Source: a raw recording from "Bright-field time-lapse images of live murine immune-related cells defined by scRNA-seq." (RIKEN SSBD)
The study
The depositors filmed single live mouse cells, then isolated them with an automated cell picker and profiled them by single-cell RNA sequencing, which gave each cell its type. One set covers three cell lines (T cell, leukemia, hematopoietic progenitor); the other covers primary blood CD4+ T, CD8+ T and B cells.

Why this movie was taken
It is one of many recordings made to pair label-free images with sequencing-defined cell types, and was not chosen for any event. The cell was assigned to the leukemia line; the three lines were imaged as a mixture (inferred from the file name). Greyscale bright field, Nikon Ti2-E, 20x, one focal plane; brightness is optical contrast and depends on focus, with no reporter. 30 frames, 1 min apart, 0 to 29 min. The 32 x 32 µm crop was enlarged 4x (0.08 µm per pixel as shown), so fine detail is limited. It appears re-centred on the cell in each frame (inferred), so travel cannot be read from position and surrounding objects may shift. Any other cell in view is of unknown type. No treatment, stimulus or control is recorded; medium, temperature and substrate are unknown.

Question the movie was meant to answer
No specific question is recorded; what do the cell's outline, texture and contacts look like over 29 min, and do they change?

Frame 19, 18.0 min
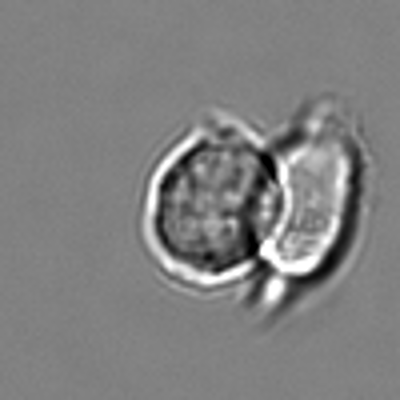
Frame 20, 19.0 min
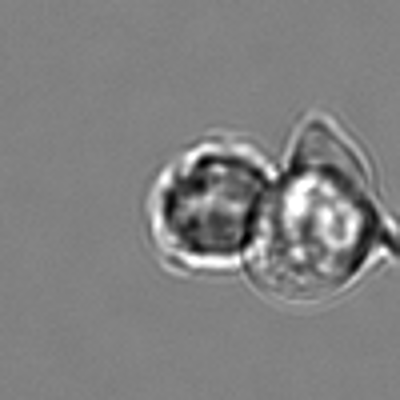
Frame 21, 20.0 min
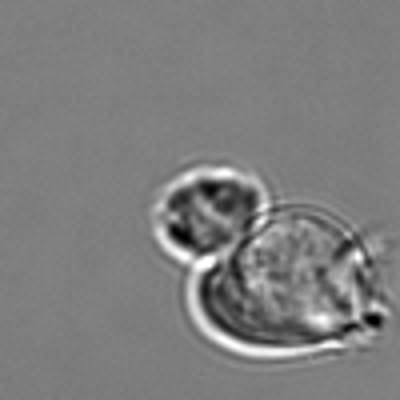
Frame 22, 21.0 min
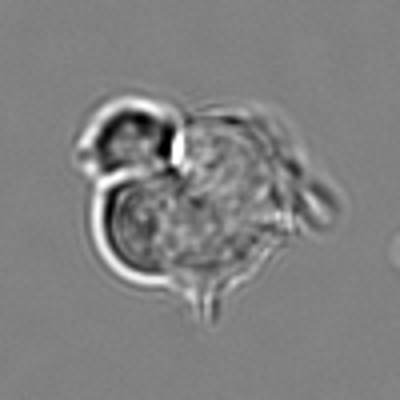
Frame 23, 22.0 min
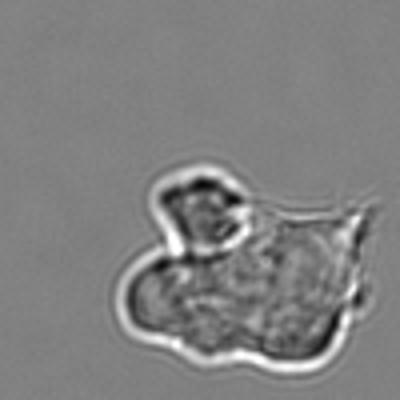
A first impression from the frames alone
The compact part loses footprint while the larger body gains it, which fits cytoplasm passing through a neck. Seen: the compact part shrinks from about 11 x 12 µm (18 min) to 8.5 x 10, 7.5 x 9 and 6.5 x 8 µm (21 min). The larger body grows from about 7 x 11 to 14 x 17 µm. At 18 min the two footprints together (roughly 165 µm² as ellipses) are close to the single cell at 12 min (13 x 16.5 µm, roughly 170 µm²). The compact part later refills to about 9 µm as the junction opens at 29 min. Inference: a separate cell keeping its volume would have to become very tall to fit so small a footprint, and from 27 to 29 min its nearly complete outline is still only 8-9 µm. A single constricted cell that empties and refills a knob explains this more simply, and goes further than the notes' argument from area alone. Overlap at 19-21 min and unknown height are the weak points.

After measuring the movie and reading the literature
A cell's knob shrinks while its body spreads
In one leukemia-cell movie a rounded part shrinks to less than half its outline area in three minutes while the attached larger part spreads, but the combined outline grows by about a third, and the film cannot show whether fluid passed between the parts or even whether they are one cell.

The tests that the claim needs, a cytoplasmic or membrane dye and a height measurement, cannot be run on this file, and the area balance it rests on came out against it. The first reader took the two parts at 18 min to add up to the earlier single cell. Segmentation gives 225 against 171 µm² at 12 min, and 239-241 µm² at 21-22 min where nothing is cut off; the rise over the earlier median is 1.26-1.46x at four thresholds. Flattening of one cell could do this; so could a second object.

What is seen, in one event of one: from 18 to 21 min the compact part falls 118, 94, 52, 49 µm² while the larger part rises 107, 111, 151, 192. The fall holds when the boundary is moved by 0.8 µm either way. The opposite trend depends on the first two split frames, where the parts are out of focus or seem to overlap: without them the correlation drops from -0.78 to -0.23. 'Refilling' rests on the last frame alone (56 to 74 µm²). Cropping makes later body areas lower bounds.

Is it one cell? I lean that way, at about 55%. Two of three other leukemia movies show knobs on necks. No approaching object disturbs the background at 14-18 min, while the same measure detects one in a progenitor movie, though it cannot see one directly above the cell. The compact part is smaller than any whole cell in five other movies (minimum 84 µm²), and its outline looks continuous with the body at 25 and 29 min. Against this, a bright disc appears inside the outline at 16 min and outlines seem to cross at 19-20 min; another object is at the crop edge at 21 min; and the crop follows the compact part in 11 of 12 frames, whereas a necked cell in plate6_65 stays centred as a whole. The crop also appears to discount knobs at 0, 8 and 13 min but not at 7 and 9 min, so that evidence is mixed. Border brightness and texture do not decide it.

Cause and mechanism are untested. In the one other movie where a trade was measured it was weak (r = -0.30). The nearest opened paper, PMC6391022, already shows cytoplasm moving into blebs while other regions retract at constant volume; PMC4328143 shows constricted balloon-shaped cells, and leukemic uropods are familiar (PMC9763939, PMC7010256). The record reports nothing on shape. What remains is one ambiguous example, useful mainly as a warning that from 18 min the tracked object may be only part of a cell, or a different cell.

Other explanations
Second cell, about 40%. FOR: bright disc within the outline at 16 min, displaced out-of-focus body at 17-18 min, apparently crossing outlines at 19-20 min; total 1.26-1.46x the earlier median at every threshold; about 177 plus a 50 µm² object would be near the 239-241 observed; another object at the crop edge at 21 min (+5.5 grey levels in a check, visible); crop follows the compact part in 11 of 12 frames, while plate6_65 with a neck stays centred as a whole (0.595 µm median, against 0.955 for body only) in 30 frames. AGAINST: no approach seen, though one could happen between frames or above the cell; the compact part would be unusually small, and it measured 118 at 18 min. Tracker evidence is mixed: at 0, 8 and 13 min the crop fits the body without its knob better (0.18, 0.75, 1.02 µm against 0.61, 2.08, 1.85), at 7 and 9 min slightly worse (1.32, 0.86 against 1.16, 0.77).
Height change without transfer (compatible with either case, not exclusive): the compact part is darker (mean 81-90 at 20-25 min, body 116-121), which may mean taller; the body may flatten.
Cytokinesis, under 5%: no mitotic rounding, unequal parts, motile body.
Pure focus or segmentation artefact, under 5%: see details; the fall survives contour and cut changes, but exact 18-19 min values may be biased by overlap.

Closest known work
Nearest, opened in passages: PMC6391022, zebrafish germ cells: cytoplasm flows into blebs while other regions retract, total volume unchanged. Same: one region gains as another loses. Differs: flow and volume measured with cytoplasmic GFP in vivo; here only 2D outlines in a mouse leukemia movie, not conserved. Left as new: at most one unverified example in another cell type.
PMC4328143 (opened, passages): pear-shaped stable-bleb cells, shape attributed to a belt-like cortical constriction. Differs: zebrafish, stable polarity.
PMC9763939 (opened, passages): leukemic B-cell line with pronounced uropods in confinement. PMC7010256 (opened, passages): CLL cells spontaneously polarise with a uropod. Differ: human, no area or volume balance in the passages read.
PMC11068741, PMC8253594 (abstracts only): leader-bleb or amoeboid migration and cofilin at bleb necks; not opened.

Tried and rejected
1. Automatic cuts leaked in frames 20, 23-27 and 29; replaced by half-region cuts, then moved by 0.4-0.8 µm as a check.
2. Junction brightness: bright border also at the knob of 0 min (173), so not evidence of two membranes.
3. Band-pass texture: parts and earlier cell overlap; no identity information.
4. Knob/body correlation in plate6_65: r = -0.30, with imperfect knob isolation; does not support a see-saw.
5. Crop re-centring as proof of two objects: mixed.
6. Repeated frames or saturation: smallest mean frame difference 7.1 grey levels, saturated pixels at most 0.7%, so no repeats and little clipping.
7. Volume from area: not attempted, height unknown.
Processing: cropping removes part of the body and re-centring hides travel, so it biases later body areas downward and could hide where a second cell came from; it cannot create the fall of the compact part, which lies wholly inside the crop. No frames were averaged or dropped (record).

